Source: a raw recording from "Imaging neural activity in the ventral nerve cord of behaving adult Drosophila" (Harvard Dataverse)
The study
The authors open the dorsal thorax of adult flies to image nerve cord neurons by two-photon microscopy while the tethered animal moves its legs on an air-supported ball.

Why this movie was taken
It is one whole trial of many, collected to assess the functional properties of Moonwalker Descending Neurons (MDN-1-Gal4 > GCaMP6s; tdTomato) in adult females. It is not known whether this trial entered the published analysis. Left: x-z cross-section of the neck connective; spots are cut axons, not individually identified, and may include other axons. Cyan: GCaMP6s (calcium); red: tdTomato (activity-independent); white: both. Cyan rising relative to red suggests calcium; shifts or changes shared by both suggest tissue motion, which is uncorrected. 0.145 µm/px horizontally; vertical is depth, scale unknown, and optics elongate spots. Fly left/right is unrecorded. Each frame averages 2 scans, smoothed, at fixed contrast. Right: infrared side view, one snapshot per frame, synchronised within about 1 frame; yellow is a computed tint for pixels that moved. Steps and walking direction are not resolved; black means no video (it covers 1.0-289.5 s). 300 frames, 0.968 s apart, 0-289.5 s. Behaviour is spontaneous except for air puffs at 60.5 and 63.4 s. No control group.

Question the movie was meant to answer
Does calcium in these axons change during the trial, and how do any changes relate in time to the fly's movements?

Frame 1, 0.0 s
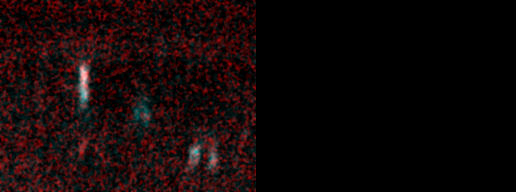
Moonwalker Descending Neurons (MDNs) carry commands from the brain to the leg circuits of the ventral nerve cord. Other work describes two pairs of them, with axons running through the neck connective, and shows that activating them makes flies walk backward (PMC8298091, PMC7710706). When an MDN fires, spikes travelling down its axon open voltage-gated calcium channels. The calcium that enters binds GCaMP6s and brightens it, rising over hundreds of milliseconds and fading over a second or more, so single spikes merge into a smoothed record. tdTomato ignores calcium and reports how much axon lies in the imaging plane. The trial asks whether GCaMP6s rises relative to tdTomato when the fly moves spontaneously or is hit by air puffs.

The plane now cuts a strong profile carrying both markers, a weaker one, and beyond it a close pair, also carrying both. The pair may be two axons, or one axon or tight bundle imaged twice because the tissue moved between the two averaged scans. The weak profile is mostly GCaMP6s, which could mean higher calcium or simply little tdTomato; a faint tdTomato-dominated patch beyond the strong axon may be another neurite. Which of these are MDNs is unknown. This gives a starting level but not yet evidence of firing, since one frame shows no change and behaviour is not yet recorded.

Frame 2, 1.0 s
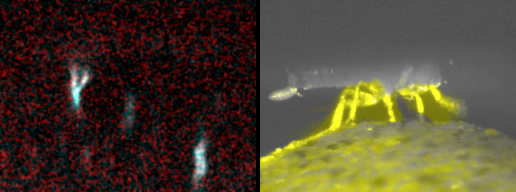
The two bright profiles probably gain calcium as the video begins with the fly already active: its legs and the ball beneath them both register motion, so the legs are probably driving the ball, although the direction is unresolved. GCaMP6s rises by about 70% in the strong axon and nearly doubles in the merged pair, while their tdTomato changes by only about 2% and 17% and the weak axon does not brighten. Calcium entering with spikes would do this; tissue displacement alone should have moved both markers together.

Leg and body muscles probably do tug on the neck connective. The strong axon looks forked and the close pair looks merged into one profile, while the weak axon has shifted and narrowed. Axons cannot branch or fuse within a second, so the tissue more likely moved between the two averaged scans. With a single step so far, the rise still needs to persist, and no video exists for the preceding frame to show when the movement began.

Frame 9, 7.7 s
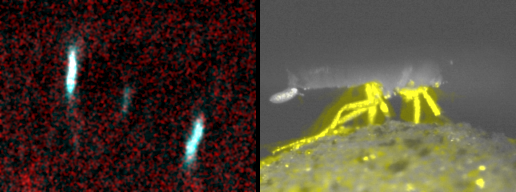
The two bright axons enter a shared high-calcium state while the fly keeps working its legs and driving the ball. GCaMP6s climbs from the first frame to 2.9 s, reaching about three times its starting level in both, and stays high to 7.7 s, when the merged profile is at its brightest so far. tdTomato also rises, but less, so the marker ratio has roughly doubled in the strong axon and risen by about three quarters in the merged one. The weak axon shows no such rise. Sustained spiking in the two bright axons is the likeliest cause. The brightest parts of both saturate the display, so the true rise is probably larger.

The legs at one end of the body stretch along the ball at 7.7 s, so this is sustained activity rather than a single twitch, and it probably keeps jolting the connective. At 2.9 s the strong, weak and paired profiles all doubled with a similar oblique offset, as expected if the tissue jumped between the two averaged scans. The close pair has since collapsed into one profile, so it may be one axon or tight bundle imaged twice. Displacement therefore adds to the brightening but does not explain the changed ratio. With no still period yet, calcium cannot be tied to movement onset.

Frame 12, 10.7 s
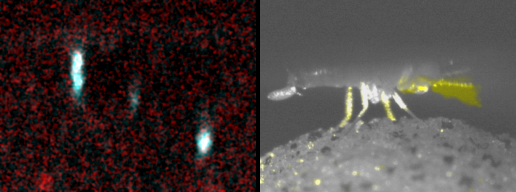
The fly stops driving the ball by 10.7 s, yet calcium stays high in both bright axons: after leg and ball motion through 9.7 s, the ball falls almost still and most legs stand planted with little motion. Legs at one end remain active, now lifted clear of the ball and sweeping through the air; these are probably forelegs reaching or beginning to groom. This is a change of behaviour rather than full rest.

The strong axon's GCaMP6s is as bright as at 7.7 s, so its spiking probably continued up to the stop. The merged profile has become shorter and lost more than a third of its GCaMP6s, with a smaller loss of tdTomato, as a modest calcium fall would produce, but it too remains GCaMP6s-rich; the weak axon stays faint. The decline is therefore not yet shared. All three profiles have shifted the same way, probably because the connective moved with the new posture. A tdTomato-dominated neurite or other structure visible at 8.7 s, and the strong axon's split outline at 9.7 s, likewise suggest motion. A calcium change linked to stopping remains unproven.

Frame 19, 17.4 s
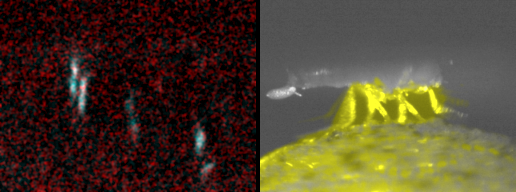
The fly goes from stationary leg sweeping to a new bout of ball-driving, while calcium in the two bright axons declines. The probable forelegs keep sweeping in the air until about 12.6 s and return to the ball around 13.6 s, with slight ball motion. At 15.5 s the legs are planted and the ball is nearly still, giving the quiet moment missing so far. By 16.5 s every visible leg and the ball are moving, and both continue at 17.4 s.

GCaMP6s falls by about 30% in both axons between 11.6 and 15.5 s, roughly twice the loss of tdTomato, as expected if spiking slowed after the ball stopped and calcium was being cleared. Both axons brighten at 16.5 s as driving resumes, but in the merged profile tdTomato brightens at least as much as GCaMP6s, and the strong axon's ratio rises only slightly. That is better explained by the connective shifting than by a burst of spikes. By 17.4 s all three profiles are doubled and the bright ones dimmer, so leg forces are displacing the tissue between scans. Movement onset brings no clear calcium rise here.

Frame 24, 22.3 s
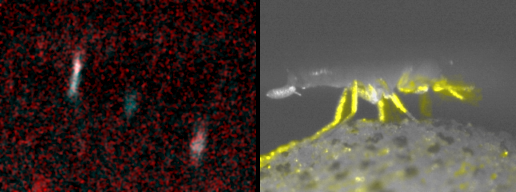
Calcium keeps falling in both bright axons while the fly drives the ball until about 21.3 s, with a brief lull at 18.4 s. By 22.3 s the ball is almost still and the probable forelegs are lifted and stretched through the air, much as at 10.7 s, so ball-driving has again given way to foreleg reaching.

The strong and merged axons have each lost about 60% of the GCaMP6s they had at 10.7 s, and both are now near or below an even marker balance. The fall runs through a pause and a driving bout alike, and is slower than the indicator alone would decay. Spiking therefore probably tapered off gradually rather than stopping, and it slowed even while the legs were working, which argues against calcium simply tracking ball-driving. The weak axon stays GCaMP6s-dominated. The merged profile's split at 19.4 s and the weak axon's doubling at 21.3 s show the connective still moving, which makes single frames uneven but does not explain a decline shared by two axons over more than 10 s.

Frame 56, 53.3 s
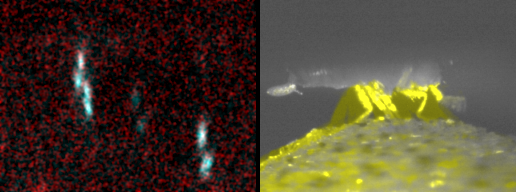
The two bright axons fall to low calcium, show a small rise, then climb into a second large shared calcium state. They become tdTomato-rich by 24-27 s although driving has resumed, gain some GCaMP6s together at 28-31 s during that bout, and fade again. Through foreleg sweeping over a nearly still ball from 33.9 to 40.7 s both are dominated by tdTomato, as expected if spiking was low and calcium had been cleared.

Driving restarts at 41.6 s and GCaMP6s begins to climb about 2 s later, rising over some 7 s to a peak near 50 s, several times the level of the pause. Both axons stay strongly GCaMP6s-rich at 53.3 s, even though the connective's movement doubles their outlines. tdTomato brightens far less and the weak axon not at all, which favours real calcium entry. The two probably share input and could be MDNs, though their identity is unproven. This rise precedes the air puffs.

Both rises began during ball-driving but lagged its restart by roughly 2-4 s, so starting to walk is not itself the trigger. Spiking may build up within a bout, or a particular action such as backward walking may recruit these axons; direction is unresolved.

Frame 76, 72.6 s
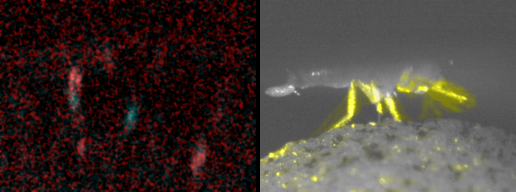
The two bright axons go through another calcium cycle, and this one starts abruptly within a second of the second air puff. First, as the fly switches from driving the ball to foreleg reaching over a still ball from 54-55 s, GCaMP6s drops relative to tdTomato in both, and by 58-60 s they are tdTomato-dominated, as expected when spiking slows and calcium is cleared. Around the first puff the forelegs come down and the legs begin driving the ball, but both axons stay tdTomato-rich in every frame up to 62.9 s.

The second puff arrives at 63.4 s. By 63.9 s GCaMP6s has roughly tripled in both axons while their tdTomato hardly changes, and the weak axon does not follow, so this is very probably a burst of spikes rather than displacement. Both stay GCaMP6s-rich to 68.7 s while the legs work, then fade, and are tdTomato-dominated by 71.6-72.6 s, with the ball nearly still at the end and the forelegs reaching.

The timing makes the puff, or the action it provoked, a likely trigger. In other work MDNs receive mechanosensory input (PMC7710706), which would fit if these are MDNs. However, the first puff drew no such response, the fly was already moving, and the 48.4 s rise shows that no puff is required.

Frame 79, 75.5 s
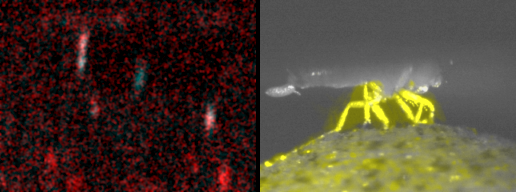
The fly switches from foreleg reaching back to driving the ball, and whether calcium follows in the two bright axons is still undecided. At 73.6 s the forelegs are back on the ball, which is moving strongly, yet both axons remain tdTomato-rich. GCaMP6s then gains a little in both by 75.5 s, but tdTomato gains about as much, so the marker ratio is essentially unchanged, and the weak axon also recovers from its doubled, dim outline.

A change shared by both markers and all three profiles points to displacement. The profiles shift together in depth, the merged axon's doubled outline sharpens, and tdTomato-dominated structures enter the plane, as if the connective had settled into a better position. A few spikes hidden beneath this movement remain possible, because GCaMP6s integrates them with a delay, but the signal would have to continue with a changing ratio before it could count as spiking. With the last puff 12 s earlier, a puff is unlikely to matter here.

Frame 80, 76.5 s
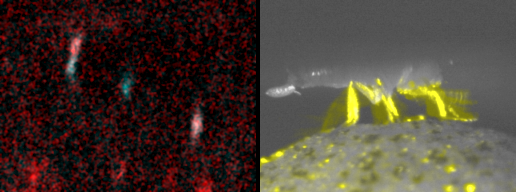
The two bright axons now show the ratio change that was missing a second ago, so a small calcium rise becomes plausible. GCaMP6s gains by a quarter to a third in both while tdTomato falls, though both still carry more tdTomato overall and the strong axon is GCaMP6s-rich only at one end in depth. A few spikes around the start of this bout would be enough; the level is far below the high state that followed the second puff.

The tissue also moves: all three profiles and the tdTomato-dominated structures beyond them shift the same way, sideways and in depth, though not by identical amounts. That suggests the connective was pushed and slightly deformed, bringing different stretches of axon into the plane, and the weak axon's slightly sharper core fits this too.

Meanwhile the fly slows the ball while its legs keep moving into a new posture, with the probable forelegs extending outward. This may be the bout faltering or a change of action; one frame cannot tell.

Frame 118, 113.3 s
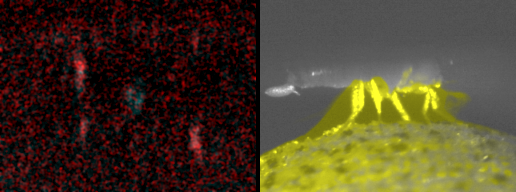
The two bright axons show two small shared calcium rises and then settle into a long low-calcium state while the fly keeps working its legs. GCaMP6s gains briefly in both at 80-82 s, and again at 90-94 s, when both come closer to an even marker balance; each is far below the level after the second puff. The ball moves throughout, slowing and speeding, with the forelegs lifting at intervals. From about 97 s driving becomes more vigorous and continuous, yet both axons stay tdTomato-rich to 113.3 s, with less GCaMP6s than at 76.5 s, as expected if spiking was sparse and calcium cleared.

This strengthens the case that leg movement and ball-driving alone do not recruit these axons; the most sustained driving so far comes with some of the lowest calcium. If they are MDNs, silence during forward walking would fit, but direction is unresolved.

Displacement continues: the weak axon splits at 94.9 s and later spreads. The tdTomato-dominated structure in line with the strong axon in depth, seen on and off since the start, is probably another neurite entering and leaving the plane.

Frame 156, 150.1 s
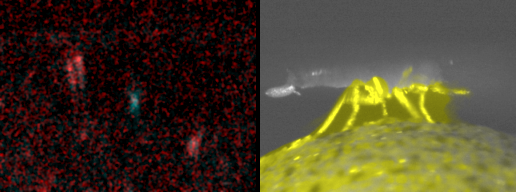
The two bright axons remain in a low-calcium state for most of this stretch, while the fly drives the ball almost continuously. GCaMP6s is at its lowest of the trial so far around 117-124 s, during some of the most vigorous driving, which fits sparse spiking. The ball slows briefly, at 119.1, 128.7 and 144.2 s, with the legs still changing posture, but never stops, so there is no true pause to compare. Driving alone clearly does not recruit these axons.

One small shared rise interrupts the state: at 145-148 s both axons gain GCaMP6s together, about doubling, just after the ball slows at 144.2 s and as driving resumes, and they fade again by 150.1 s. A few spikes would explain it. It is far smaller than the 48.4-53.3 s rise, so whatever accompanied that one, a rarer action or an internal state, is probably absent here.

The strong axon looks slightly more balanced at 125.9 s, but the merged profile does not follow, so this is not the shared signal expected from common input. The strong axon doubles at 150.1 s, the merged profile's tilt reverses between 131.7 and 144.3 s, and tdTomato-dominated structures come and go, so displacement continues.

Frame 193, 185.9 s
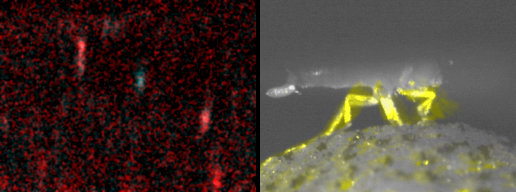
The two bright axons go through another large shared calcium cycle, ending their long low-calcium phase. They are still tdTomato-rich at 159.7 s, when the ball briefly slows. As driving picks up at 160.7 s GCaMP6s about doubles in both, and after a small dip it climbs to a peak at 164-166 s, several times its earlier level, most likely because spikes are admitting calcium. No puff is near, so the trigger was probably internal or tied to an unresolved action; around the peak the ball is slower and the forelegs lift at intervals.

GCaMP6s then falls quickly: it has roughly halved by 167.5 s and is back near its low level by 169.4 s, as expected if spiking stopped soon after the peak and the indicator simply decayed. The ball speeds up as calcium falls and is driven vigorously for most of the time to 183.9 s, so the fall does not reflect waning movement. A slight rise in both at 173-174 s is the only later sign of spiking before 185.9 s, when the ball is slow and both axons are tdTomato-dominated.

Displacement contributes, because tdTomato also brightens near the peak, but less than GCaMP6s, and the weak axon does not brighten.

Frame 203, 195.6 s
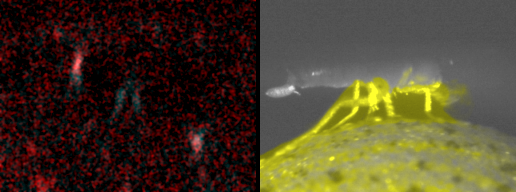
The two bright axons stay in their low-calcium state as the fly resumes ball-driving. From 185.9 to 187.8 s the probable forelegs reach or shift over a slow ball; by 188.8 s the legs drive it strongly, and they are mostly still doing so at 195.6 s. GCaMP6s wavers slightly from frame to frame in both axons, but they remain tdTomato-rich overall and no rise stands out from this variation, so spiking was probably sparse or absent across this restart.

A clean restart of driving without a clear calcium response argues against a signal tied to bout onset.

The changes in shape are better read as displacement: the merged profile splits at 192.7-193.6 s, the weak axon doubles at 195.6 s, and the merged profile's slightly paler core then has no clear counterpart in the strong axon.

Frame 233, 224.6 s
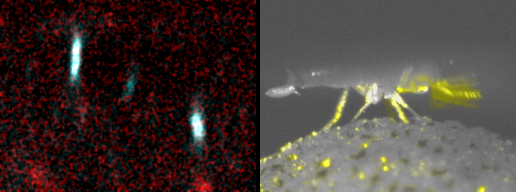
The two bright axons first show a moderate shared calcium rise and then enter another large one, which begins while the legs are still driving the ball. Both stay low to about 207 s. From 210 to 220 s they gain GCaMP6s together, two to three times over, reaching a nearly even marker balance around 214-218 s during steady driving, and then dip at 221.7 s.

GCaMP6s climbs again at 222.6 s as the ball slows, and by 223.6 s, with the legs driving once more, it has roughly doubled again in both axons. By 224.6 s both are strongly GCaMP6s-rich, the ball is nearly still, the supporting legs are planted and the probable forelegs sweep through the air. Because the rise leads the stop by one to two seconds, spikes probably accompanied the last steps or the preparation to stop rather than standing or sweeping. Similar foreleg sweeping at 37.8 and 72.6 s came with low calcium, so that action alone is insufficient.

All three axons shift together in depth and tdTomato also brightens somewhat, so displacement contributes, but the weak axon does not brighten and the outlines are single at 224.6 s, favouring real calcium entry.

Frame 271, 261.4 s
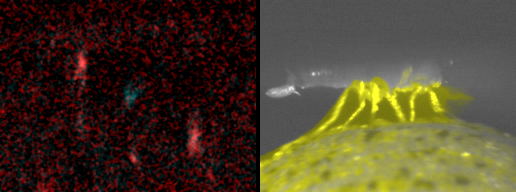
The high-calcium state ends quickly once the ball is still: GCaMP6s in both bright axons halves within about 3 s of the peak, and by 230.4 s both are tdTomato-rich. Spiking probably ceased around 225 s, leaving calcium to clear, much as it did after the peak near 165 s. The supporting legs stay planted over a still ball to about 237 s while the forelegs keep moving, and no new rise begins in that pause, so the event does not signal standing or foreleg sweeping.

Driving resumes around 239 s, and from 242 to 250 s both axons share a moderate rise, coming closest to an even marker balance at 243.9-244.9 s and again at 248.8 s. The ball moves in short, uneven bursts and the forelegs lift repeatedly in this period. Both fade by 252 s, before the pause at 254.6-255.6 s and while the legs are still driving, and vigorous driving at 260.4-261.4 s finds both low and dim. Driving therefore accompanies this rise but still does not suffice. Displacement adds to it, since the merged profile's shape changes and the weak axon spreads, but a gain in both bright axons relative to tdTomato over 8 s probably includes real calcium entry.

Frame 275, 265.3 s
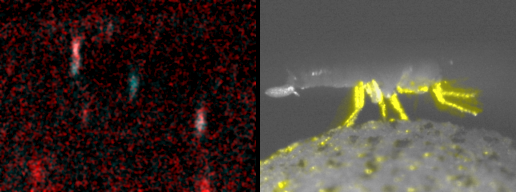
The two bright axons probably undergo a small calcium rise as driving falters and briefly stops. They are tdTomato-dominated during vigorous driving at 261.4-262.4 s. Both gain GCaMP6s at 263.4 s, when the ball briefly slows, and hold it through continued driving at 264.3 s. At 265.3 s the ball is nearly still and the forelegs stretch through the air; the merged profile keeps a balanced core, but the strong axon is GCaMP6s-rich only at one end in depth.

A few spikes around these transitions would explain a gain lasting about 2 s. Its timing echoes the larger event at 224.6 s, which likewise began before the ball stopped, so spikes may accompany the approach to a stop rather than the stop itself. Displacement remains a serious rival: the strong axon doubles at 263.4 s, the weak axon changes shape, and tdTomato-rich structures become prominent at 265.3 s.

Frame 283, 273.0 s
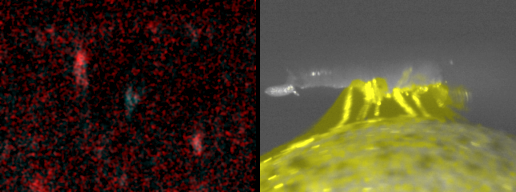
The small calcium rise around 265.3 s dies away, and both bright axons return to their low-calcium state. The merged profile loses its balanced core by 266.3 s and is mostly tdTomato-rich from 268.2 s. The strong axon keeps some GCaMP6s until about 270.1 s, then becomes tdTomato-dominated at 272.1-273.0 s. Indicator decay after a few spikes would fit, although the unequal time courses mean a shared event is not established.

The legs drive the ball again at 266.3 s, so the stop a second earlier was only a lull. A real pause follows from 267.2 to 271.0 s, with supporting legs planted and only the forelegs sweeping. It brings no burst like that at 224.6 s, further weakening a general stopping signal.

Driving restarts at 272.1 s and is vigorous by 273.0 s, without a GCaMP6s rise so far. A delayed rise remains possible. The weak axon's looser outline at 273.0 s probably reflects renewed displacement.

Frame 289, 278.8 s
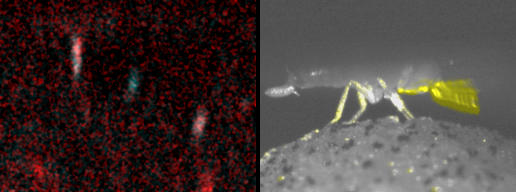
The two bright axons go through a modest, shared calcium rise, the delayed one left open at 273.0 s. Starting tdTomato-dominated, both gain GCaMP6s from 273.9 s, one to two seconds after driving restarted, and climb for about 3 s of vigorous driving. They peak at 276.9 s, at roughly four to five times their level at 273.0 s, just as the ball slows. By 277.9 s the supporting legs are settling and the forelegs have lifted into the air; both axons are slipping back toward tdTomato by 278.8 s, with the ball nearly still and the forelegs sweeping.

Spikes spread through the bout, followed by calcium clearance once it ends, would explain this. Because the rise begins early in the bout, it cannot simply signal the stop. It resembles, on a smaller scale, the climb that followed the restart of driving at 41.6 s.

All three outlines double at 276.9 s, so the connective was moving. Yet doubling alone should not shift the marker ratio in both bright axons, and the weak axon does not brighten, which favours some real calcium entry.

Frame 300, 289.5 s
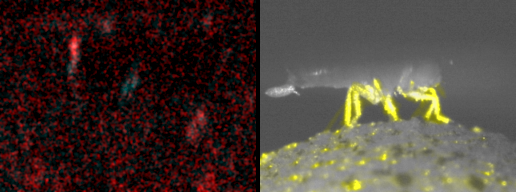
The two bright axons probably have one more small calcium rise, again as driving gives way to a pause. While the legs drive the ball at 280.8 s both are dim and smeared. At 282.7 s, as the ball slows and the forelegs lift, both gain GCaMP6s, the strong axon mainly at one end in depth, without a matching rise in the weak axon. By 284.7 s, over a nearly still ball, both are tdTomato-rich, and they stay tdTomato-leaning through renewed driving to 289.5 s. A few spikes near the transition would fit, but the uneven gain and all three outlines splitting at 287.6 s keep displacement a rival.

Across the trial, calcium very probably does change in these two axons. Large shared rises fill the opening seconds and recur at 44-57 s, just after the second puff, at 161-168 s and at 223-227 s, with smaller ones between, while the weak axon stays level. The large rises began or were first seen with the legs driving the ball, yet most driving brought none. The second puff was followed at once by a rise, but no puff is required. Whether backward walking is the missing trigger, and whether these are MDNs, remains unresolved.

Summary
MDNs are descending neurons; other work shows that activating them drives backward walking. Spikes in a descending axon admit calcium, which brightens GCaMP6s, while tdTomato follows how much axon lies in the imaging plane. Two bright axon profiles, each possibly a bundle, and one weak GCaMP6s-dominated profile were followed here.

The fly alternated between ball-driving and pauses with probable foreleg sweeping (for example 10.7, 22.3 and 37.8 s). Both bright axons became strongly GCaMP6s-rich relative to tdTomato five times, most likely from spiking: from the opening seconds to about 15 s, fading slowly to 25 s; at 44-57 s; at 64-70 s, abruptly after the second puff; at 161-168 s; and at 223-227 s. The last four ended with a decay of about 1-2 s time constant. Smaller shared rises came at 28-31, 90-94, 145-148, 210-220, 242-250 and 274-278 s, among others. From 97 to 144 s calcium stayed low despite the most continuous driving of the trial. By 289.5 s both axons were tdTomato-rich, with the legs moving but the ball slow. The connective moved repeatedly throughout.

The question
Partly answered. Calcium very probably changes in the two bright axons: their GCaMP6s rises and falls together across the trial (rank correlation 0.88), much more closely than their tdTomato (0.37), and the weak axon does not follow. tdTomato brightens somewhat during large rises, from displacement or GCaMP6s light leaking into its channel, but too little to explain them.

The relation to movement is loose. The later large rises began while the legs drove the ball, that at 223 s one to two seconds before a stop, and none began in the two longest pauses (34-41 and 226-237 s). The opening rise was already under way when video began, with the fly driving. But the fly was moving for most of the trial, so this is weak evidence, and vigorous driving usually came with low calcium. After the second puff GCaMP6s tripled within a second, whereas the first puff drew nothing. Unresolved walking direction and uncertain identity leave backward-walking recruitment untested.

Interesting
1. The two bright axons share their rises, large and small, while the weak one does not. They lie about 18 µm apart and could be left and right partners. Other work reports that the four MDNs are coupled by gap junctions and respond together (preprint, PMC13001486). Confident in the sharing, not in identity. Trace axons to their cell bodies, and compare motion-corrected ratios with calcium-insensitive GFP replacing GCaMP6s.

2. Large events come in two durations: over 10 s (opening and 44-57 s) and about 4-7 s (after the puff, 161-168 and 223-227 s). Firing may be either sustained or brief, perhaps serving different actions. Low to moderate confidence, because only five events were seen. Record spikes electrically, with leg tracking and ball rotation.

3. A puff may recruit these axons. MDNs receive mechanosensory input in other work (PMC7710706). In this and two other trials of the same fly, five of nine puffs were followed within about 3 s by shared rises larger than most of those at other times, but two drew none and the fly usually moved as well. Low to moderate confidence. Deliver repeated puffs to a standing fly, classify walking direction, and test whether silencing MDNs removes the response.

